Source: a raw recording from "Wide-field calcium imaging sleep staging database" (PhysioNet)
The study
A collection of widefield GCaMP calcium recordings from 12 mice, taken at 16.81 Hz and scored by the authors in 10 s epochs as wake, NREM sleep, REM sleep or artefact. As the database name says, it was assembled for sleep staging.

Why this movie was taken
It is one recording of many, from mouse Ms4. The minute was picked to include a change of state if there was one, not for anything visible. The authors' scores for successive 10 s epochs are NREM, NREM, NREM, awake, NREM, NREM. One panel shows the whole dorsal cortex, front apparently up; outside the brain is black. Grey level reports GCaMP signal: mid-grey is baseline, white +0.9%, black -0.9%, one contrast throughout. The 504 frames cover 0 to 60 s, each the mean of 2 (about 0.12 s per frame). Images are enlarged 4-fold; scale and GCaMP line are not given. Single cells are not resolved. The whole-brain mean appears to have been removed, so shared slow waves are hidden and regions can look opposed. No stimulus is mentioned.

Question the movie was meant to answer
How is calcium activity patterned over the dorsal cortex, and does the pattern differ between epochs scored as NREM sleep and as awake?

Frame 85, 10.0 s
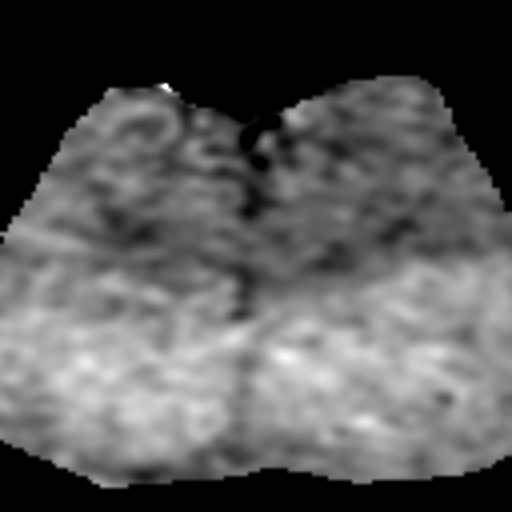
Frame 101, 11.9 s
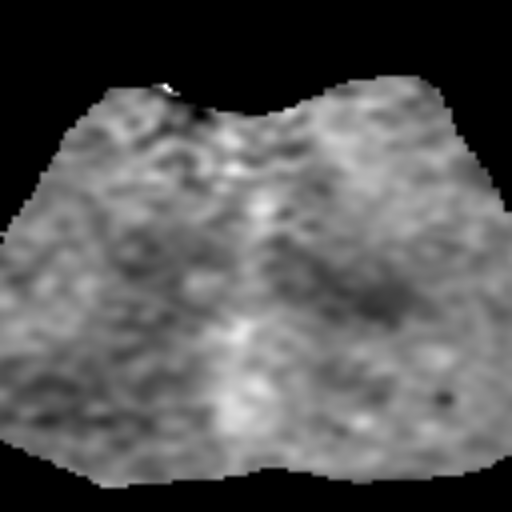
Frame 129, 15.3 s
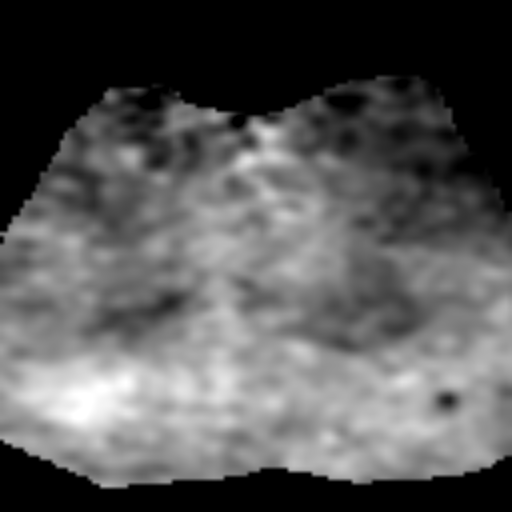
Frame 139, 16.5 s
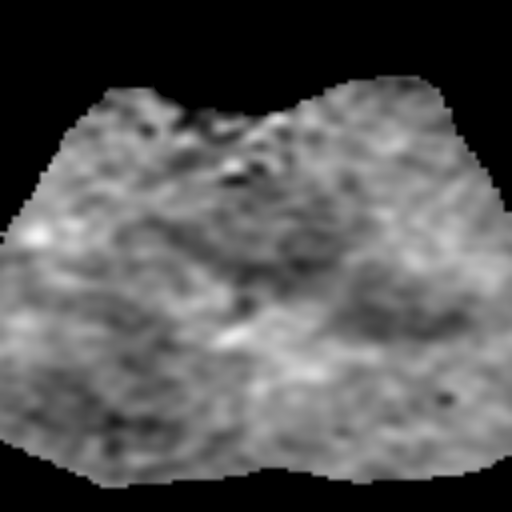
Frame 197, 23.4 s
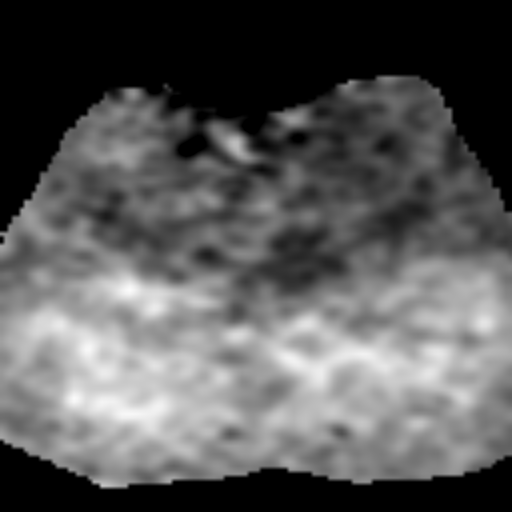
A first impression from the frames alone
Parietal bursts are followed about 1.5-2.5 s later by a low in much the same cortex. Seen: the burst at 10.3 s precedes a dip at 11.9 s (mainly hemisphere B). The band at 20.5 s precedes a low at 22.2 s in A. The weak burst at 25.6 s precedes paired lows at 27.3 s. The burst at 28.4 s precedes the deep core at 30.8 s, and the parietal activity at 57.3-58.1 s precedes the low at 59.9 s. At 28.4-30.8 s the low falls almost exactly on the burst site. Known: NREM silent periods usually follow active ones within fractions of a second, whereas functional hyperaemia peaks about 1-2 s after local activity and absorbs fluorescence. Inference: some long lows, including those scored awake, may be delayed blood-volume responses rather than neuronal silence. The streaky, vessel-like cores fit this. The dips at 52-55 s have no equally clear preceding burst, so there may be a second, neural kind of low.

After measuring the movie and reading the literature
Dips after bursts are no special delayed response
In this mouse's cortical movies dim spells came before bright spells as often as after them (20 against 16 of 36 bursts), so a special after-effect 2 seconds later is not shown, although part of the slow signal follows a fixed, vessel-like streak pattern that brightens, not dims, about a second after nearby activity.

During NREM sleep cortex alternates between active and quiet spells, and blood volume follows activity by about a second. The first reader saw five parietal bursts followed 1.5-2.5 s later by lows and proposed delayed absorption by blood. The test that would settle this, raw fluorescence beside reflectance, cannot be run here.

The bursts are real, but only one of five lows is large and new: left core falls from -0.04 to -0.77% around the 28.4 s burst. Two merely return to the pre-burst level. In four movies of this mouse, lows followed 16 of 36 bursts and preceded 20, at the level of phase-randomised surrogates and regardless of filtering. Ordinary slow alternation in a mean-removed signal is enough. Power against a small delayed dip was only 5-20%, so one is not excluded.

The suspicion about vessels fares better, with limits. The core and streaks form a fixed pattern, shared with three other recordings of this mouse (r 0.74-0.86) and with neither of two other mice. Using a template from the other recordings, the pattern is inverted in 6 of 11 lows, absent in 3 and upright in 2; it is upright in 4 of 6 bursts. It explains about 5% of fine-scale variance. The lows at 53 and 55 s lack it, which agrees with the reader's idea of two kinds of low, but does not show the second is neural.

The sign opposes the proposal. Pattern pixels are brighter than their surround 0.7-1.2 s after it is active in 4 of 4 Ms4 movies (r 0.33-0.46; 0.39-0.58 with an adjacent ring, against 0.13-0.19 for non-vessel controls). Shifted masks reproduce part of this; specificity is clear in 2 of 4. The midline brightens late significantly in 1 of 4.

Processing could have made much of this. Mean removal forces regions to oppose; a ratiometric correction that is too strong would brighten vessels when blood volume rises; movement, which correlates with the core in one axis (-0.62), is not excluded. Averaging two frames cannot create a one-second lag.

Known work fits: haemoglobin lags spiking by 1.16-1.28 s (PMC7758068), and a Washington University GCaMP study at this frame rate notes possible overcorrection (PMC5648115). I infer an over-corrected vascular residual riding on slow alternation. The record does not state the correction and its paper was not found. Nothing new biologically remains; the use is a caution against reading dark cores as silent cortex.

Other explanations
(a) Delayed hyperaemic ABSORPTION makes the lows (the reader's idea), about 12%. For: right timescale, vessel-like core, the 28.4 -> 30.8 s case. Against: no post/pre asymmetry; vessel excess is positive at 0.7-1.2 s and no negative excess at 0.5-2.5 s was significant (small negatives at 2.5 s, -0.15 in fc6 and -0.13 in fc5 with the ring driver, untested). Injected negative responses did not remove the positive peak and shifted the minimum only modestly, so a weaker absorptive part could coexist.
(b) Neural down-period, about 25% for some lows. For: lows at 53 and 55 s carry no streak pattern (r -0.01, 0.01) although the core is -0.58% at 55 s, agreeing with the reader's remark that these may be a second kind. Against: no burst-locked timing; not testable without electrodes.
(c) Global-mean removal, a likely contributor (about 50%). For: spatial mean SD 0.005%; frontal cortex opposes parietal at zero lag. Against: it adds one value per frame and cannot make fine fixed structure.
(d) Brain movement or window change, about 20%. For: a focal spot steps up at about 23.8 s; core correlates -0.62 with the fitted vertical-shift coefficient, 0.29 with horizontal; a second spot correlates 0.35 with core. Against: shift gradients explain 0.9% of fine variance, against 5.5% for the template; main spot-core correlation -0.004. These use processed frames, where static vessel contrast is largely divided out, so movement is not excluded.
(e) Favourable choice of pairs: 2 of 5 named pairs do not fall below the pre-burst level; lows precede bursts as often.

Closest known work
Nearest: PMC5648115 (opened in passages), Washington University Thy1-GCaMP6 widefield at 16.8 Hz with 523 nm ratiometric correction. Same: raw fluorescence falls after activity by absorption, correction reverses it, and the slow decay 'possibly indicates overcorrection'; GCaMP/HbO2 offset about 0.6-1.5 s. Differs: evoked, anaesthetised and awake; the passages read do not show a vessel-shaped residual in scored sleep.
PMC7758068 (opened in passages): in mouse NREM total haemoglobin lags multi-unit activity by 1.28 s (1.16 s at awake rest), with stronger coupling in NREM. Same timescale; differs: reflectance with electrodes, no GCaMP.
PMC12119086 (opened in passages): apparent GFP changes of about 1% attributed to vessel occlusion; says the problem is well recognised in widefield. Differs: mainly two-photon, behaving mice.
Left as new: only the description of a fixed streak residual in 4 movies of one mouse in this public dataset; no new biology.

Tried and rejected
Burst-triggered averages, four regions, six movies, against surrogates: no excess post-burst low. Thresholds 1.5 and 2 SD: followed 9/22 and 3/9, preceded 12/22 and 5/9. Injection control: asymmetry test underpowered. Fast-activity envelope as driver: inconsistent lag. Unmasked fine-structure correlation (0.98-1.0) was edge-inflated; redone with eroded masks. Same-movie template for burst/low maps was circular; redone with a template from other recordings, which weakened it. Shifted and mirrored masks: lag partly non-specific. Adjacent-ring driver and interleaved non-vessel control: lag survives. Rigid-shift fit: 0.9% of fine variance, but dy correlates -0.62 with core. 'Only 252 distinct frames' was wrong.

